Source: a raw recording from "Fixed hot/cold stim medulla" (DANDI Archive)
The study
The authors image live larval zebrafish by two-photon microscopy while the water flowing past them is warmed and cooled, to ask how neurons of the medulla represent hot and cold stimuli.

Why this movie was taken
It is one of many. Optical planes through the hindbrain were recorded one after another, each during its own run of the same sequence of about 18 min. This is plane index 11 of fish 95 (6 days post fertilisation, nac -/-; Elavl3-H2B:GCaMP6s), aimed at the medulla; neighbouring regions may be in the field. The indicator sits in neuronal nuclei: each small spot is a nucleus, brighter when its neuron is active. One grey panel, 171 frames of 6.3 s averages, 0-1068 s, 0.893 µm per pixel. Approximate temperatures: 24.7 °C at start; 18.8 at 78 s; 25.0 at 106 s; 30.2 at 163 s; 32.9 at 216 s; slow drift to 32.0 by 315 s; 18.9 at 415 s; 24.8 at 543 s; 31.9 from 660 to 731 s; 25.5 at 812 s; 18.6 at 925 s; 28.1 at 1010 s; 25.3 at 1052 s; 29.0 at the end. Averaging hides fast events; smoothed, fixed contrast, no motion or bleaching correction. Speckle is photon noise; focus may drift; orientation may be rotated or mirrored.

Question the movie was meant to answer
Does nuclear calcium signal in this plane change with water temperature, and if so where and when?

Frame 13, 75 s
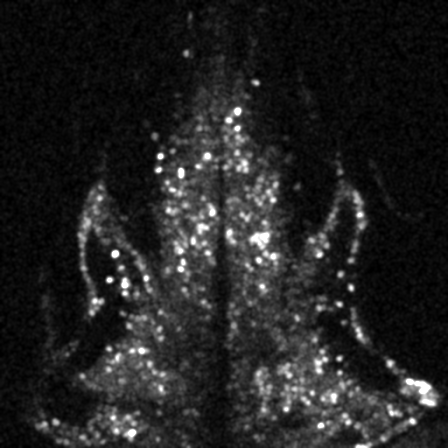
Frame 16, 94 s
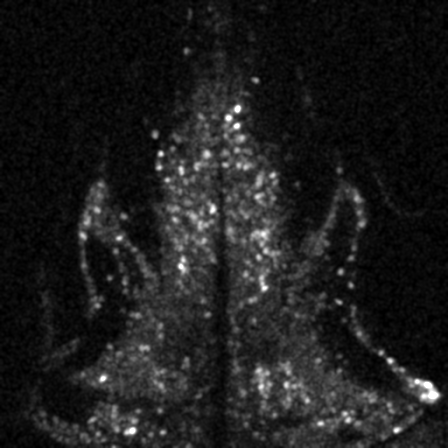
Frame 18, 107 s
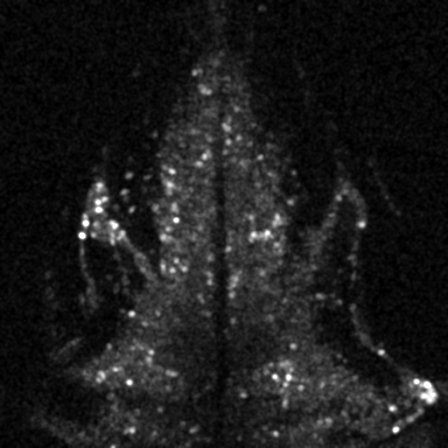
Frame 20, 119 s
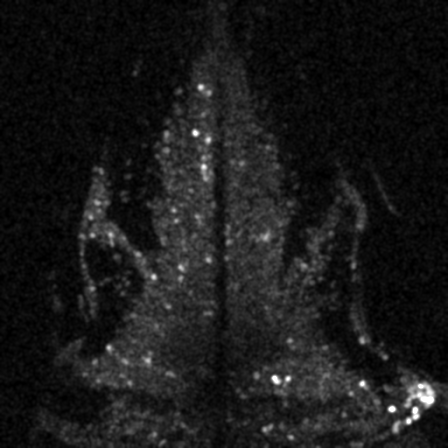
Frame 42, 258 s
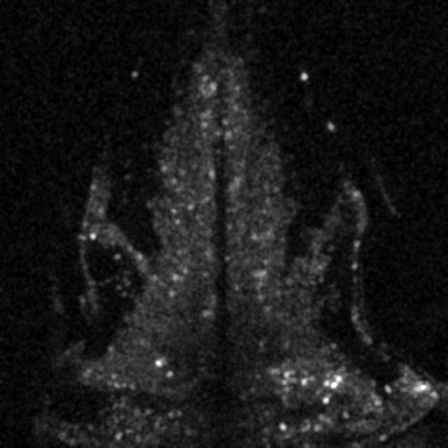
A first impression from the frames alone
A one-sided ganglion-like cell group fires together near the ends of cold periods. Seen: the same compact trio lights at about 75, 484-496, 924-936 and 974 s in matching positions, while brain landmarks and ear walls largely hold at 484 and 974 s. Water was falling, constant cold, or just starting to warm, so no single temperature variable fits. Inference: three of the four events lie close to a programme switch (low at 78 s, low at 925 s, rewarming just after 967 s), and the fourth comes about 15 s before rewarming at 499 s. Vibration or flow from the heater or valve, or self-motion, could drive statoacoustic or lateral-line neurons. No such burst is evident at the 415 s low, which argues against a simple low-temperature trigger.

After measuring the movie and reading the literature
A few side-lying neurons burst together in cold
In one imaging plane of one larval zebrafish, three or four nerve cells beside the hindbrain lit up together in repeated bursts only when the water was colder than about 21 °C; heater or valve switching does not explain them, and whether the cells lie in the brain or in a ganglion next to the ear is not settled.

What cannot be tested comes first. There is no tail record, valve log or ganglion marker, so neither the cause of each burst nor the identity of the cells can be settled. The rest rests on one plane of one fish.

The bursts are real. Three or four nuclei beside the left hindbrain rise together from about 22 units to 133-214 at 75, 496, 930 and 974 s. Tissue around them, with the cells masked, does not change at the bursts in constant cold. Cells A and B follow each other with r = 0.99, and 0.91 on frame-to-frame changes, among the top three of 141,011 pairs; C is looser. Averaging over 6.3 s means that finer synchrony is unknown.

The timing in the original note is incomplete. Weaker responses also occur at 414, 433, 911 and 955 s. Overall, 20 of 31 frames below 20 °C are active, 3 of 19 at 20-23 °C and 0 of 121 at or above 23 °C. Cold is therefore a condition for firing, though it does not set the moment of each burst. Silence at every warm-side programme change speaks against vibration or flow from the heater or valve, but a sensitivity to switching that exists only in the cold is untested. Cold gating is not special to this group: 23 of 532 nuclei show it.

Repetition is weak. In two neighbouring planes, run separately, single nuclei in the same pocket peak late in the cold, but by a fixed test only 1 of 25 (z9) and 0 of 19 (z13) do so in both plateaus, and correlation with this group is about 0.5. The exact group was found in 0 of 5 other movies.

The 'ear' is undecided. Another fish shows a similar pocket filled with neuropil, which suggests brain, but in fish 95 the pocket is nearly as dark as outside the animal: 2-3% of brain level against 43%. 'One-sided' is also weak, because cells of the right pocket are cold-active on other time courses and the two sides look cut at different depths.

My reading is a few cold-gated neurons with a shared input or burst mechanism, which is inferred. Movement or arousal in the cold is the main rival for the timing. The nearest paper opened, PMC10310322, already describes cooling-responsive neuron classes in larval zebrafish; PMC8996001 describes a calcium surge in deeper cold. What is left is a compact co-bursting group, not found in print in a limited search. The source record is silent and no source paper was found.

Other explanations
(1) Vibration or flow from heater/valve switching: about 5%. Against: no response at the programme changes in the warm part (106, 137, 163, 194, 216, 315, 543, 629, 660, 731, 812 s), with 0 of 121 warm frames active; bursts at 433, 484 and 955 s lie off switches. For: bursts at 75, 414, 930 and 974 s do lie near switches. A sensitivity to switching that exists only in the cold cannot be tested without logs.
(2) Focus or tissue shift: about 3%. Against: local structure steady. Focus does drift with temperature in this film. The nearby large nucleus D being dark at 484 and 974 s is no independent proof, because D has its own cooling-phase response.
(3) Movement or arousal in the cold: about 20%. For: irregular burst times and a faint near-midline partner (238,311), plateau r 0.81. Against: that partner is dim (about 11 units) and only 0.49 on differences; few nuclei join at 974 s. No tail record.
(4) Peripheral ganglion cells with cold-sensitive activity: about 35% as to location; the ear outline is not excluded.
(5) Selection: the group was picked from 532 nuclei. 23 of 532 share the cold gating; 6 of 532 rise late in both plateaus (0.8 expected if independent); tight pairs are common in other planes (difference r above 0.9: 9 in z9, 0 in z13, 134 in z0, 17 in fish 85, 92 in fish 62; some may be shared motion). A cold-gated cell is ordinary; only the co-bursting of a compact group is left.

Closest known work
Nearest opened: PMC10310322 (passages read), MINE, eLife 2023, larval zebrafish thermal stimulation; it sorts neurons into functional clusters, including slow-cooling-responsive ones (forebrain-enriched) and rate-of-heating ones in the hindbrain. Same: temperature-tuned neuron classes. Differs: no compact co-bursting group in the passages read. PMC8996001 (passages read): gradual cooling, tested at 11 °C, gives a calcium surge in pretectum and hindbrain. Same: more calcium signal in cold; differs: colder, described as a regional surge. PMC12151342 (passages read): mixed-selectivity neurons for temperature and behaviour, bearing on rival 3; no such group in the passages. PMC5985529 tried but not in the open collection. PMC6173758 seen only as a search abstract, not opened. Left as new: irregular synchronous bursts, gated by cold, in one compact group of three or four nuclei in one plane of one fish.

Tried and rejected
Focus/motion: surroundings steady with cells masked. One merged cell: A and B separated by dark pixels. Switch-locking: silent at warm switches, extra bursts off switches. Right-hand partner: none with matching bursts in z11; in z9 a right group looked alike by eye, but (330,301) is sustained and 0 of 34 right-pocket nuclei rose late in both plateaus; also 0 of 27 in z11 and 0 of 30 in z13. My own reading of the pocket as neuropil was tested by brightness and was not supported in fish 95 (2-3% of brain level against 43% in fish 62), so I withdrew it as a firm claim. Late-rising nuclei exceed the independence expectation in all 6 planes (6 vs 0.8, 18 vs 2.6, 7 vs 0.7, 4 vs 0.8, 6 vs 3.1, 11 vs 2.1), which may only reflect repeated temperature tuning.
Could processing produce it? Not the bursts: fixed contrast and 1.3 px smoothing cannot create a 6-to-10-fold rise confined to these spots. But each frame averages 6.3 s, so synchrony finer than that is untested; and the brightest frames clip (2-3 frames per cell), so peak heights are lower bounds. Smoothing can mix B and C, not A and B. The movie is a full run, not an excerpt.

